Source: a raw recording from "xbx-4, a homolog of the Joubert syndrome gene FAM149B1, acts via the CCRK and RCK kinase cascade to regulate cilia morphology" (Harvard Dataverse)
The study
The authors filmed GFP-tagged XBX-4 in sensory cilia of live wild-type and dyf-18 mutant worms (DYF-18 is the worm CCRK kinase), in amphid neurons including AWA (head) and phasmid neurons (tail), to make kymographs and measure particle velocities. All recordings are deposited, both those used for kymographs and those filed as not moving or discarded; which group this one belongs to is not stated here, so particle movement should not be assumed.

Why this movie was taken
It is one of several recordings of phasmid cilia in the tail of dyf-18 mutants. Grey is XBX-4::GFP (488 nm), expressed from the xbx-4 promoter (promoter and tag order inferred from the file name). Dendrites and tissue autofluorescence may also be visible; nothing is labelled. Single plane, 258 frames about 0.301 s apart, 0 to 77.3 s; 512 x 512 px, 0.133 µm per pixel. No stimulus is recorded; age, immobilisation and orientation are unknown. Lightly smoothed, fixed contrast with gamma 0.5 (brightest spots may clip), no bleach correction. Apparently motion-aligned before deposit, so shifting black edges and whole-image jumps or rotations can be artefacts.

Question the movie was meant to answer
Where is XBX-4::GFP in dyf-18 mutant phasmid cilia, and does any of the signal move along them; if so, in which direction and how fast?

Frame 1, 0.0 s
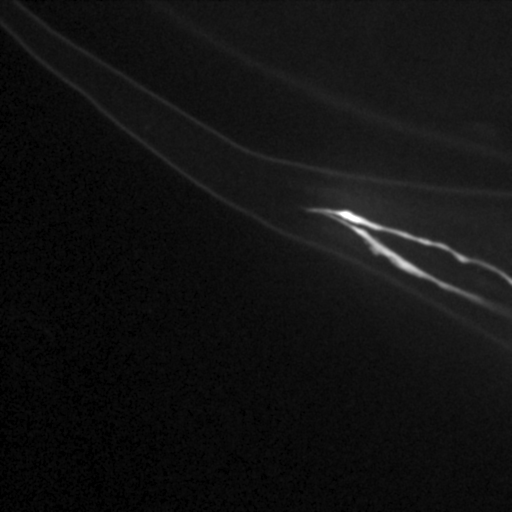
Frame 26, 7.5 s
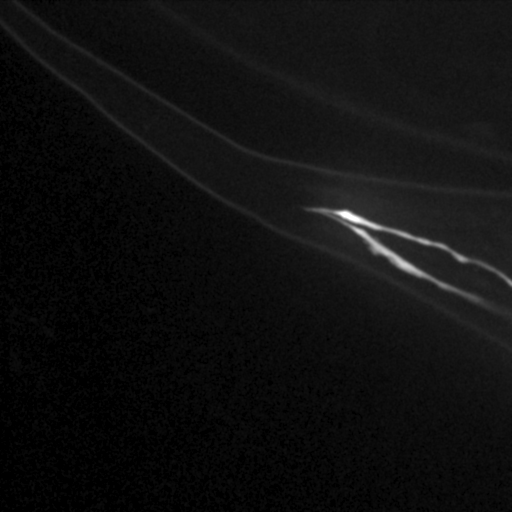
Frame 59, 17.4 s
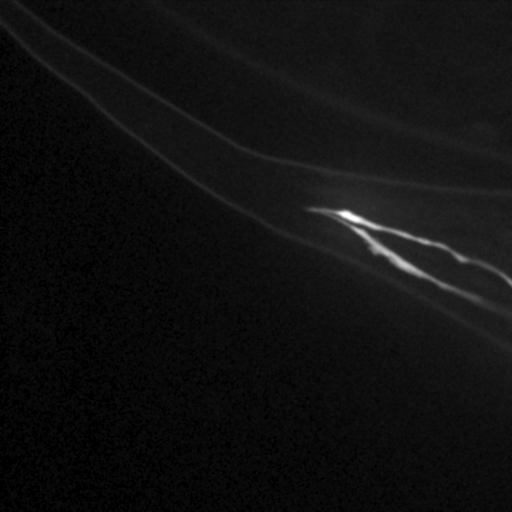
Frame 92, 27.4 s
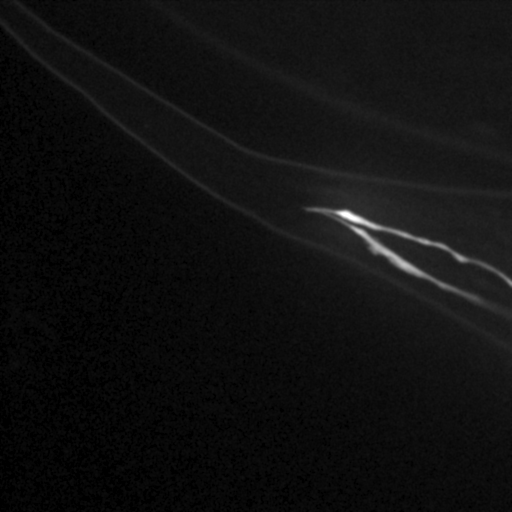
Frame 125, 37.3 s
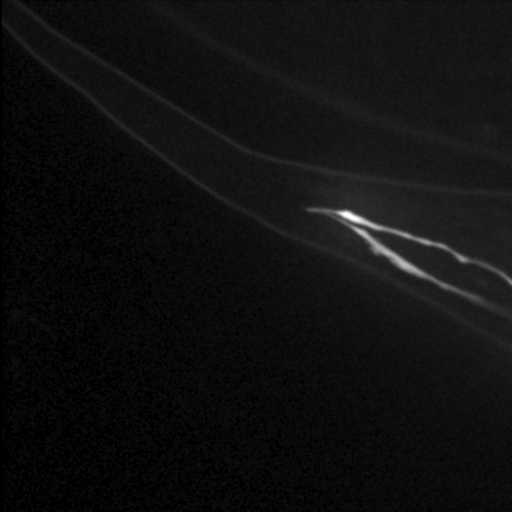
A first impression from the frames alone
Slow transport is confined to the cilia: about 0.1-0.3 µm/s there, about 0.5-1 µm/s in the dendrite of the same organ. Notes 1-8 measure XBX-4::GFP packets going tipward at about 0.2 µm/s in the presumed cilia, while a dendritic packet heads for the ciliary base at about 1 µm/s between about 41 and 54 s. The dendritic packet acts as an internal control: a cold, starved or heavily anaesthetised worm would probably slow both compartments. Known biology puts dynein in the dendrite and kinesin-II/OSM-3 in the cilium. I infer that the slowing is specific to ciliary transport, as expected if loss of DYF-18 changes IFT motors or axonemal microtubules. XBX-4 might instead be only loosely coupled to trains that themselves run at normal speed. The packets are faint against stationary signal, and the comparison with two wild-type recordings rests on few animals.

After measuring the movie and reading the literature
Slow cargo in cilia, one fast dendrite packet
In three worms lacking the kinase DYF-18, all 30 detected tipward tracks of the Joubert-syndrome protein XBX-4 in tail cilia ran at 0.33 µm per second or less, whereas 5 of 6 in two normal worms ran at 0.48 or more; a single clump in one mutant dendrite travelled at about 1 µm per second, too few to show that the slowing is limited to cilia.

The claim that slowing is specific to cilia fails its needed test here: there is no wild-type dendritic speed to compare with, and the mutant side is one packet.

Phasmid neurons send a dendrite to the tail, ending in a sensory cilium. Two processes converge on a thin tip. I take the outer 5-6 µm as cilia and the slender parts beyond the swellings as dendrite, by shape and comparison with wild type.

The cilia carry slow tipward traffic. The lower cilium peaks at 0.20 µm/s tipward, about six times the shuffled maximum, in all thirds of the movie. Sixteen tipward tracks in the two cilia span 0.09-0.25 µm/s, none rootward. In the upper cilium they are clear only for about 30 s. Drift is too small to explain this, and the streaks survive without temporal high-pass.

Across movies, 30 of 30 tipward tracks from three dyf-18 animals run at 0.33 µm/s or below, and 5 of 6 from two wild-type animals at 0.48 or above. The sixth is 0.22, the method favours slow lines, mutant 186 is only about two-fold slower than wild type, and 183 could not be scored. Movie 151 also has three slow rootward tracks.

The dendritic packet is there: 12 µm toward the cilium at 1.03 µm/s between about 43 and 55 s. A brief intensity change overlaps only its start. The same dendrite also holds slower candidates at 0.17-0.54 µm/s with scores not far below, so slow movement is not confined to cilia. None of six other dendrite paths has a clear counterpart; injected 5% packets were recovered in four.

A fast packet argues against a wholly sluggish animal. It does not say what is slowed in the cilium, since dendrite and cilium presumably use different motors and tracks. Loose coupling of XBX-4 to faint normal trains remains possible, because 2% test streaks were missed. Cause and dependence on DYF-18 are untested.

The ciliary comparison is probably the authors' own, because the record lists quantified velocities; the paper could not be opened. The nearest paper opened shows directed dendritic transport and different ciliary motion for another cargo in wild-type phasmid neurons, so a difference between compartments needs no mutation. CCRK-RCK loss is known to alter IFT. What may be new is one fast XBX-4 packet in a mutant dendrite. Many dendritic packets in both genotypes, with an IFT marker in a second colour, would decide.

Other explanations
1. XBX-4 loosely coupled to trains of normal speed (about 0.3). For: faint fast lines in both directions in some mutant kymographs; in the upper 157 cilium and 151 the high-passed power is 1.1-1.3 times shuffle at 0.8-1.0 µm/s tipward. Against: ratio 1.0 in the lower 157 cilium. Not decisive: injected 2% streaks there gave only 1.10, 4% 1.37, and rootward ratios of 1.1-1.3 occur in both genotypes.
2. Globally sluggish animal: cold, starved or anaesthetised (about 0.15). Against: the one fast dendritic packet; slow cilia in 3 mutant animals. Immobilisation is unrecorded and compartments may respond differently.
3. Drift, sliding or filtering artefact (under 0.03). Against: shift at most 0.35 px; streaks also appear in a kymograph without temporal high-pass; direction is strongly one-sided.
4. Normal slow travel through the transition zone or proximal segment (about 0.15); the visible thin part is only about 5 µm and segment identity is inferred. Against: wild-type outer stretches are mostly faster.
5. Overexpressed reporter aggregates (about 0.1); not testable here.
6. The dendritic packet is ordinary dendritic transport, uninformative about dyf-18: very likely, and compatible with the best explanation.

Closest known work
Nearest opened paper: PMC9300729 (passages). OCR-2 in wild-type C. elegans phasmid neurons: directed dendritic transport toward the base (1.5 µm/s in its simulation) and different, location-specific motion in the cilium. Same: fast dendrite, different cilium, without any mutation. Differs: wild type, other cargo. What is left as new: slow XBX-4 in dyf-18 cilia (probably the source's own) and one fast XBX-4 packet in a dyf-18 dendrite.
PMC8692433 (source; not openable): same protein, mutant and movies.
PMC9391949 (opened): same laboratory; dyf-18/dyf-5 restrict cilium length, with IFT and microtubule stability altered; no XBX-4 speeds.
PMC3555793 (opened): in IMCD3 cells MRK knockdown left IFT speed unchanged, MOK knockdown raised it; this does not support a general slowing on kinase loss.
PMC12237634 (passages): review citing DYF-5 in train turnaround (PMC12086565) and tubulin unloading (PMC9407615); both originals unavailable.
PMC11217292 (passages): dyf-5 mutations suppress hyperactive OSM-3; no speeds in passages read.
Memory only, not opened or found: Burghoorn 2007, dyf-5 mutation reducing kinesin-2 speed in C. elegans cilia, which would make ciliary slowing in dyf-18 expected.

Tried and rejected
First kymographs were dominated by an intensity step at 41-45 s; replaced by per-frame gain, offset and slope fitting. The first trace of the lower process jumped to the brighter upper one; replaced by a fixed trace. 183 not scored. 196 cut to 130 frames before position jumps. High-pass search for faint fast ciliary trains inconclusive. The 186 dendritic candidate near -0.8 µm/s was set aside because it coincides with a movement jump at about 57 s. Correction on re-reading a check: six, not five, other dendrite paths were scored, with 5% injections recovered in four.
Could processing have made it? The movie is a single plane, with no projection. Kymographs average a line 3 px wide and use smoothing and slow-trend removal. These can add dark flanks but not a one-sided direction; streaks are visible without temporal high-pass, and frame shuffling removes the peak. The gamma was undone before measuring. Pre-deposit alignment is not ruled out as a small contributor.

